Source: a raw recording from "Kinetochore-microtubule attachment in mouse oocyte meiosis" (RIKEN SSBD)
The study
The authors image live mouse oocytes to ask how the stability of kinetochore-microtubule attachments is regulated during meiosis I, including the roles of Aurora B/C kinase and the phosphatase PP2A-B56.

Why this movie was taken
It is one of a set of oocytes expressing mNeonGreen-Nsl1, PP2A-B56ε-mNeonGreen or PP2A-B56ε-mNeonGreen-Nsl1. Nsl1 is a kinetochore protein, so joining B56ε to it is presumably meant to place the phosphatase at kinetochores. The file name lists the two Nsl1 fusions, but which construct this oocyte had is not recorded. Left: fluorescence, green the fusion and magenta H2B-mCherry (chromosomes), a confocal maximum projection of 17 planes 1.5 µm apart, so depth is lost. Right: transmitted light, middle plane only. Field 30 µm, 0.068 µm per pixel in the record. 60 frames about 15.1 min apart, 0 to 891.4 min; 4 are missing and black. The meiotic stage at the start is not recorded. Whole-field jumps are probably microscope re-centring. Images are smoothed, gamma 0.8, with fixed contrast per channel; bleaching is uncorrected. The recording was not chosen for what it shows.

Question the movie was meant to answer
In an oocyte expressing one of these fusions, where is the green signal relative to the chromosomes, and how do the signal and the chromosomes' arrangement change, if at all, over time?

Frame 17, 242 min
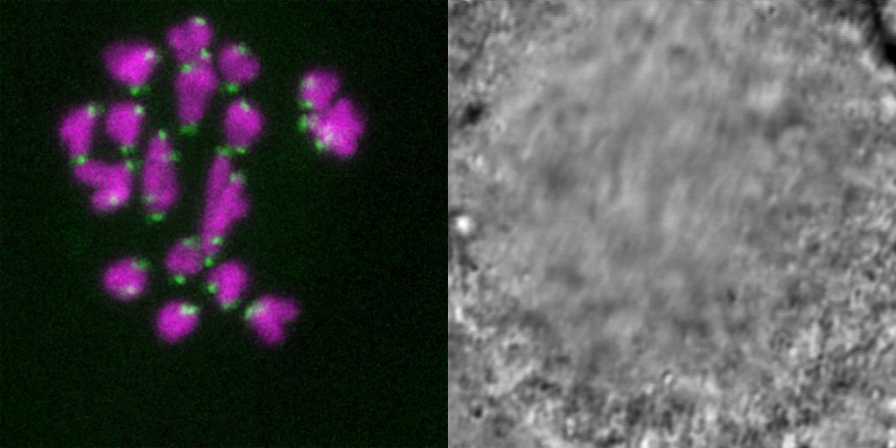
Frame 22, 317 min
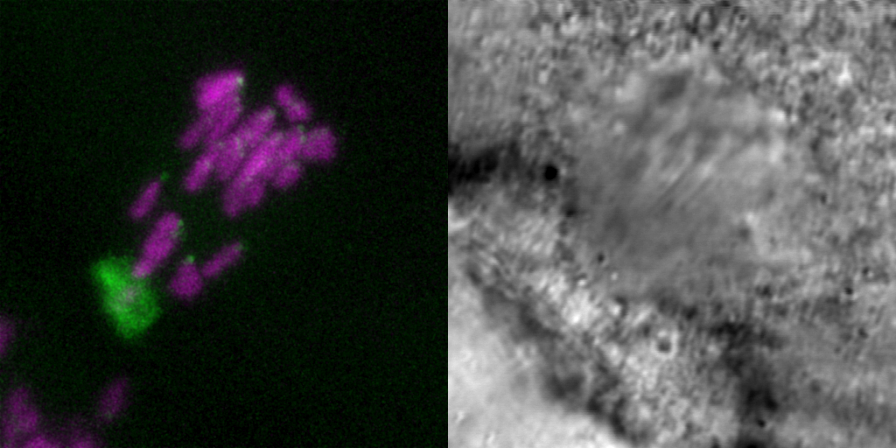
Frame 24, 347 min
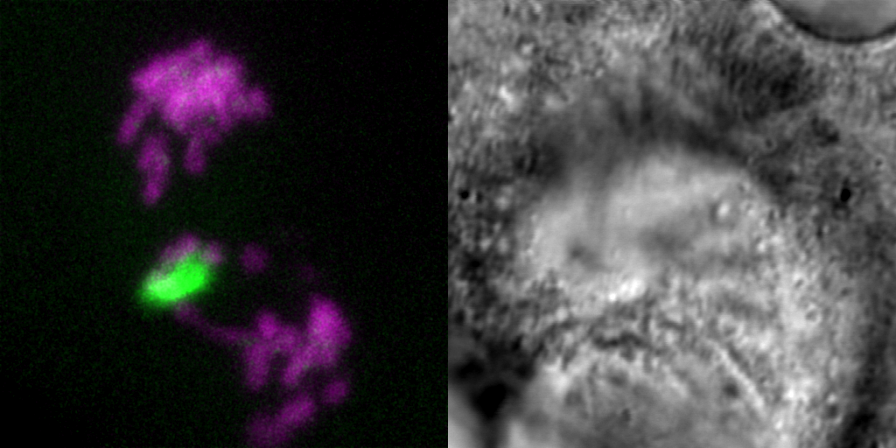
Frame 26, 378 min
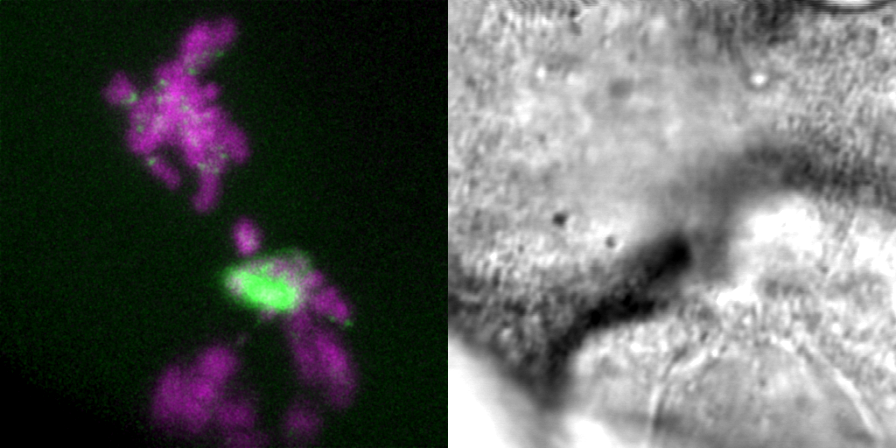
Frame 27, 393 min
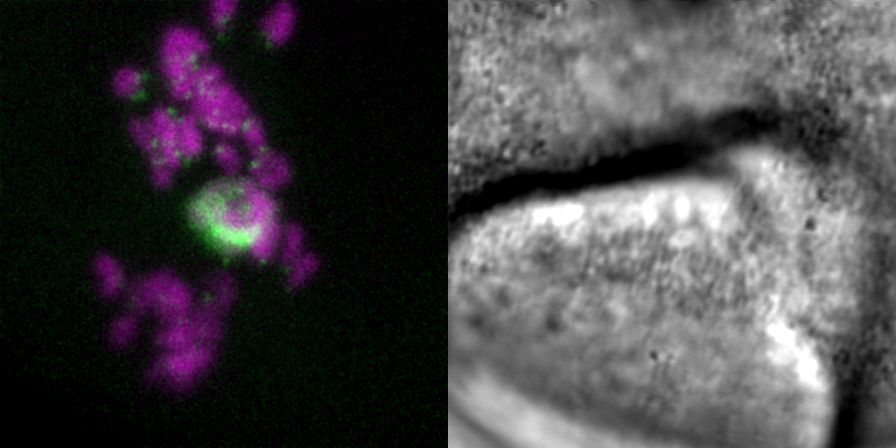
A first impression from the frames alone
A dense midzone patch of the fusion appears within one frame interval while kinetochore foci fade. Seen: at 302 min there are crisp kinetochore foci and no midzone signal. At 317 min a patch about 5 by 3 µm, brighter than the foci had been, sits between the sets, and it brightens by 347 min while foci become barely detectable. Notes record the same gathering in the other two oocytes that divided. Established: B56 can bind central-spindle KIF4A in mitosis, and oocyte kinetochores bind Prc1, which moves to the midzone. Inference: either kinetochore-bound fusion relocates, or a cytoplasmic pool is captured at the midzone while kinetochores independently lose it. An Nsl1 fusion at the midzone would be the more surprising outcome.

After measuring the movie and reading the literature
Kinetochore-marking fusion gathers between chromosomes in anaphase
In two of three dividing mouse oocytes a glowing protein dimmed at the kinetochores and gathered strongly midway between the separating chromosomes, whereas the third, which probably carried a different version of the protein, kept clearer kinetochore signal and showed only a small dot at the division site.

At anaphase I the fusion in this oocyte changes address. Through 302 min it marks kinetochores with no detected signal between the chromosomes. At 317 min a green, nearly histone-free disc about 5.8 by 3.3 µm lies between the sets, and its content nearly doubles by 347 min. The brightest kinetochore foci fall to about a third and partly return by 378 min. Diffuse green on chromosomes falls much less, and histone sharpness falls a little after 317 min, so 'fading' applies to foci and is only partly measurable. The patch later becomes a cup and a rod, as a midzone turning into a midbody might.

Three of the four oocytes divide. L25 repeats the behaviour: specks scatter across the midzone while foci are fading, strengthen in the next frame, and a disc is seen later. L3 does not: no patch lies between its sets, and only a compact dot remains at the oocyte-polar body boundary. Its foci dip for two frames, then recover. L4 never divides. So the strong patch is present in 2 of 3.

The same two oocytes exclude the fusion from the nucleus before envelope breakdown, while L3 and L4 concentrate it there, and they enter anaphase earlier. The simplest inference is B56ε-mNeonGreen-Nsl1 in main and L25 and mNeonGreen-Nsl1 in L3 and L4, with B56 driving the midzone pool. This rests on two oocytes against one; construct identity is not recorded.

Where the material comes from is open. The patch exceeds summed foci under a narrow filter, but not reliably under a wide one, and not if all chromosomal green is counted. Kinetochore transfer, cytoplasmic capture or both remain possible. Microtubules, PRC1 and KIF4A were not imaged, so the receptor is inferred.

Could processing have made it? A maximum projection can bring a body at another depth into the gap, and it distorts summed intensities. Chance overlap is unlikely: the patch appears at anaphase, in the midzone, in both oocytes, and changes shape with cytokinesis. Smoothing and per-movie contrast forbid absolute comparison across oocytes, and clipping hides the true peak.

B56 at an oocyte's anaphase I central spindle is known in worms, B56 binding to KIF4A in human cells, and kinetochore Prc1 followed by midzone Prc1 in mouse oocytes. I found no print report for B56 at the mouse oocyte midzone, but the source paper's text and figures could not be read. It is a new case of a known kind, useful mainly as a caution about kinetochore-tethered phosphatase after metaphase.

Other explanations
1. Kinetochore/chromosome-bound fusion moves to the midzone as the main source. For: reciprocal timing; L25 frame 20 shows foci and scattered midzone specks together; the broad budget allows it. Against: mean on-chromosome green falls only from about 0.08-0.10 to 0.055-0.068 in main, and foci return by frame 26 while the patch is large. 0.25 as main source; compatible with B56-driven capture. 2. Nsl1/Mis12 itself goes to the midzone. For: L3, putative Nsl1 alone, has a small midbody-like dot, and its foci also dip (0.335 at frame 30, 0.188 at 31, 0.260 at 32, 0.337 at 33, 0.441 at 34), so dimming is not unique to the other class. Against: L3's dot is 5-7 times smaller in signal than the patches. 0.15. 3. B56 removes Dsn1 phosphorylation and speeds kinetochore disassembly: explains foci, not the patch; 0.25 as a contributor. 4. Aggregate, debris or autofluorescence. For: an unexplained green body appears near L3's cortex at frames 49-50, and L3's dot could be one. Against, for the patches: appear at anaphase, in the midzone, in 2 of 2 nucleus-excluded oocytes, no magenta. 0.06. 5. Construct assignment wrong, or difference due to expression level: 0.2.

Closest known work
Nearest, PMC7787666 (opened): in C. elegans oocytes the B56 subunits move from midbivalent/kinetochores to the anaphase I central spindle (PPTR-1 exclusively), through BUB-1's LxxIxE motif. Same: B56, oocyte, anaphase I, midzone. Differs: worm, no kinetochore tether. PMC7108865 (opened): B56 binds KIF4A by LxxIxE plus a basic patch, and cites Bastos 2014 (not opened) for the anaphase central spindle; human mitotic cells. PMC7253481 (opened): mouse oocyte Prc1 is at kinetochores, then at the anaphase I midzone; different protein. PMC8595645 (opened): Dsn1 phosphorylation stabilises anaphase kinetochores; HeLa. PMC6398977 (opened): B56 isoforms; midzone only in its reference list. PMC7072534 (opened): passages read do not describe B56 at the mouse oocyte midzone. PMC6065292 (abstract): Kif4a on mouse oocyte spindles. PMC10979585 (abstract): KIFC3, centromere to midbody in mouse oocytes. Left as new: a B56 or B56-Nsl1 fusion at the mouse oocyte midzone, if the construct assignment holds.

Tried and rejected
Material budget: my first claim, that the patch holds 2-3 times the kinetochore pool so relocation is insufficient, did not survive a change of filter size or counting of all chromosomal green and is withdrawn. Reading L3 as keeping all its foci: narrowed, as it dips at frames 31-32. First reader's note that the gathering occurs in both other dividing oocytes: true only as a small dot in L3. Bleaching: foci recover. Illumination: background rises at frame 26, not at 22-25. L4 as a negative control: rejected, no anaphase. A check detector also took merged foci, so used only for large objects. The off-chromosome detector misses main's patch from frame 26, when chromosomes overlap it, and L25's patch is cut by the field edge at frame 21. Display contrast is set per movie, so only within-movie ratios are comparable. Searches for B56 at the mouse oocyte midzone found none.

